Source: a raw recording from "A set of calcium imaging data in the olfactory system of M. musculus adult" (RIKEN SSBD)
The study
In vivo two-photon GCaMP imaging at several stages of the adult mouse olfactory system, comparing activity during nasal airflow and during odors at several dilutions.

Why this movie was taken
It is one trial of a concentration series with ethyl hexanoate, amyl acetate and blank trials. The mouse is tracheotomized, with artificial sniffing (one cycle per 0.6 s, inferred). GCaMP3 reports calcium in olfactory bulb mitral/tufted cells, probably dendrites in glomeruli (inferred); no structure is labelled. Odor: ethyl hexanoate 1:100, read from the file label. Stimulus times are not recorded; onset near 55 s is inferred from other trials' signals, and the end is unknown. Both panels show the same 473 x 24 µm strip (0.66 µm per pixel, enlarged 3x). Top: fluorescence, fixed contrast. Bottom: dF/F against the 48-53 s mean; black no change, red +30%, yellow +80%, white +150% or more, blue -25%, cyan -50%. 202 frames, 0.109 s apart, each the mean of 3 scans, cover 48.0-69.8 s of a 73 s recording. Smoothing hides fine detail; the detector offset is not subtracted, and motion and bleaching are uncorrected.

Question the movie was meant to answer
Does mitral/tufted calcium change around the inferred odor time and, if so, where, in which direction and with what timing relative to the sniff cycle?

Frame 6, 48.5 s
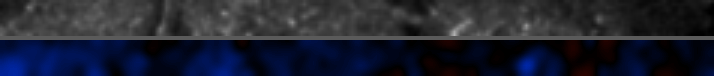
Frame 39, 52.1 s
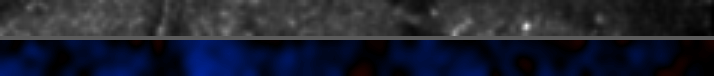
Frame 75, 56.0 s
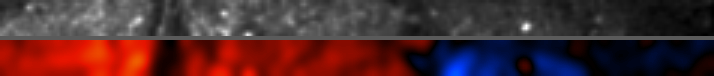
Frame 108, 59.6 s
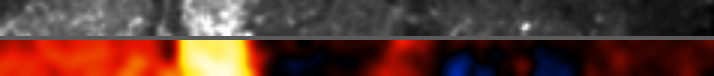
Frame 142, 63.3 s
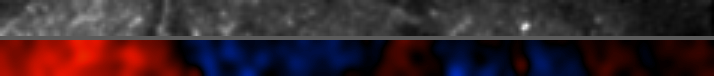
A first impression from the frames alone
Excitation narrows over about four airflow cycles: neighbouring dendrites drop out just before the strong glomerulus makes its largest jump. Seen: at 56.0 and 56.7 s the whole territory between the gaps is excited together. By 57.3 s the neighbouring stretch has mostly fallen back toward baseline while the strong group is still climbing. The strong group makes its largest step between 57.3 and 57.9 s, and the border between the two is then sharp. The loss therefore starts before the strong group reaches full activity. Inference: a broad first response is sharpened within a few sniffs. Possible causes are lateral inhibition already recruited at moderate activity, rapid adaptation of the neighbour's sensory input, or release of the strong glomerulus from inhibition. The late, steep step suggests supralinear recruitment, but rising odor concentration and slow GCaMP3 summation are alternatives.

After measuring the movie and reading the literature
One neighbor fades while strong odor response grows
In one recording of a mouse smelling a strong odor, two neighboring patches of smell-relay nerve fibers brightened together, but within about four artificial sniffs one faded toward its resting level while the other kept growing, and the fading began before the growing patch took its largest step.

What cannot be tested comes first: these files have no second trial at this dose, no image of sensory input, no odor trace and no drug. The cause is therefore open, and the claim is one pair of territories in one trial.

Within that limit the sequence is there. After ethyl hexanoate 1:100, the strong group and its neighbor brighten together for two sniffs. The neighbor's cycle mean then runs 0.28, 0.15, 0.08, 0.05, while the strong group's peaks climb 0.63, 1.06, 1.62, 1.84, with the largest step between 57.3 and 57.9 s. The neighbor fell in 33 of 33 sub-regions, the strong group made its largest step there in 15 of 15, and the order survives 6 of 6 choices of cycle window. The drop is about 4.8 sd of no-odor changes but only 1.4 times the largest of 73. Averaging, lateral drift, clipping and spill do not produce opposite changes in adjacent tissue.

The headline is too wide. Across the strip, excitation did not narrow: excited bins went from 16 to 22-23 of 35 as other territories were recruited. The sharp border is largely the existing edge of the strong group gaining contrast.

The causes are undecided. The neighbor's fall shows no clear gradient with distance from the strong group, and the neighbor is already suppressed at 1:2700 before the strong group passes threshold. A territory on the right is suppressed before the strong group passes threshold in 4 of 4 odor trials, although at 1:300 the strong group was already climbing, leaving 3 clear cases; the blank also has occasional dips. Broad inhibition is thus plausible but unproven, and long-range inhibition from the strong group is not excluded. Adaptation of the neighbor's input fits as well. Release of the strong group is unlikely, since it grows at 1:300 with little neighbor response. Growing steps exclude linear summation of a constant drive, but not rising concentration or a supralinear indicator.

The full sequence appears in 0 of 4 other movies. A weak rise and fall of the neighbor occurs at 1:300 and, below baseline, with amyl acetate. The strong group rises in the blank too.

The phenomenon is known in kind. PMC8059884 reports adapting and facilitating glomeruli in the same field, dependent on concentration and matched by glutamate input. What remains new is the pairing, weak fading and strong facilitating, in one example. The source paper could not be read. Repeated 1:100 trials with glutamate imaging in this strip would separate fading input from inhibition.

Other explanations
Probabilities are for contributing and may overlap.
(a) Broad inhibition not specific to S cuts N short (0.45). For: territory R (x 450-570) goes 4-5 sd negative before S passes 3 sd in 4 of 4 odor trials. Against: at 1:300 S had already begun climbing from its own low level (-0.22 to -0.12 to -0.01), so only 3 of 4 are clear; in 1:100 R is already negative while N is excited, so time courses differ; R and N also dip beyond 3 sd at times in the blank; PMC8059884 found M/T suppression nearly always with reduced glutamate.
(b) Lateral inhibition from S onto N (0.2). For: N falls as S climbs, and N is low in every trial in which S is active. Against: no clear distance gradient, and N was negative before S passed threshold at 1:2700. Long-range inhibition need not have a gradient, so this is not excluded.
(c) Release of S from inhibition by N (0.05). Against: S grows at 1:300 where N barely responds.
(d) Adaptation of N's receptors or terminals, or intraglomerular feedback (0.4). For: N is clearly excited only at the highest dose, briefly. Against: adaptation is reported mainly in strongly responding glomeruli; no presynaptic data.
(e) S's steep step reflects rising odor concentration or supralinear GCaMP3 (0.5). Growing steps exclude simple linear summation of a constant drive, nothing more.
(f) Motion, focus, saturation or spill from S (under 0.05): N falls while S grows several-fold.

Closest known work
Nearest: PMC8059884 (opened, passages). Same: successive inhalations give adapting, facilitating and suppressive signals on M/T dendrites; raising concentration makes some glomeruli adapt while others in the same field facilitate (Figs 4A, 5E by text and caption); M/T calcium follows glutamate. Differs: there strongly responding glomeruli adapt and weak ones facilitate; here the weak one fades and the strong one facilitates. Only that reversed pairing, in one example, is left as new.
PMC8578712 (opened, passages): slow dynamics across inhalations, adaptation reduced by ionotropic glutamate receptor block; not neighboring territories.
PMC12236928 (opened, passages): short excitation window then inhibition from other glomeruli, including a late glomerulus weakly driven by ethyl butyrate; within one sniff, in M/T cells.
PMC11908152 (opened, passages): excitation and suppression grow with dose, non-monotonic glomeruli; states the decrease is not rapid adaptation.
PMC3610170 (opened, passages): no matching passage found.
PMC6397952, PMC4672005, PMC4801895, PMC6367436 (openings only).

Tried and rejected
- Narrowing across the strip: came out against; excited bins rise from 16 to about 22 of 35.
- Distance gradient in N's fall: none clear.
- Odor collapse: the left territory continues.
- Lateral drift and clipping: too small.
- Linear GCaMP3 summation for S: its steps grow.
- Repeat of the full sequence: 0 of 4.
- Specificity of S: S rises to about 0.3 (peak 0.47) in the blank near 56.6-58.4 s, so its exact steepness should not be over-read.
- Corrected from my first version: the N drop is not several times any no-odor change, only 1.4 times the largest.

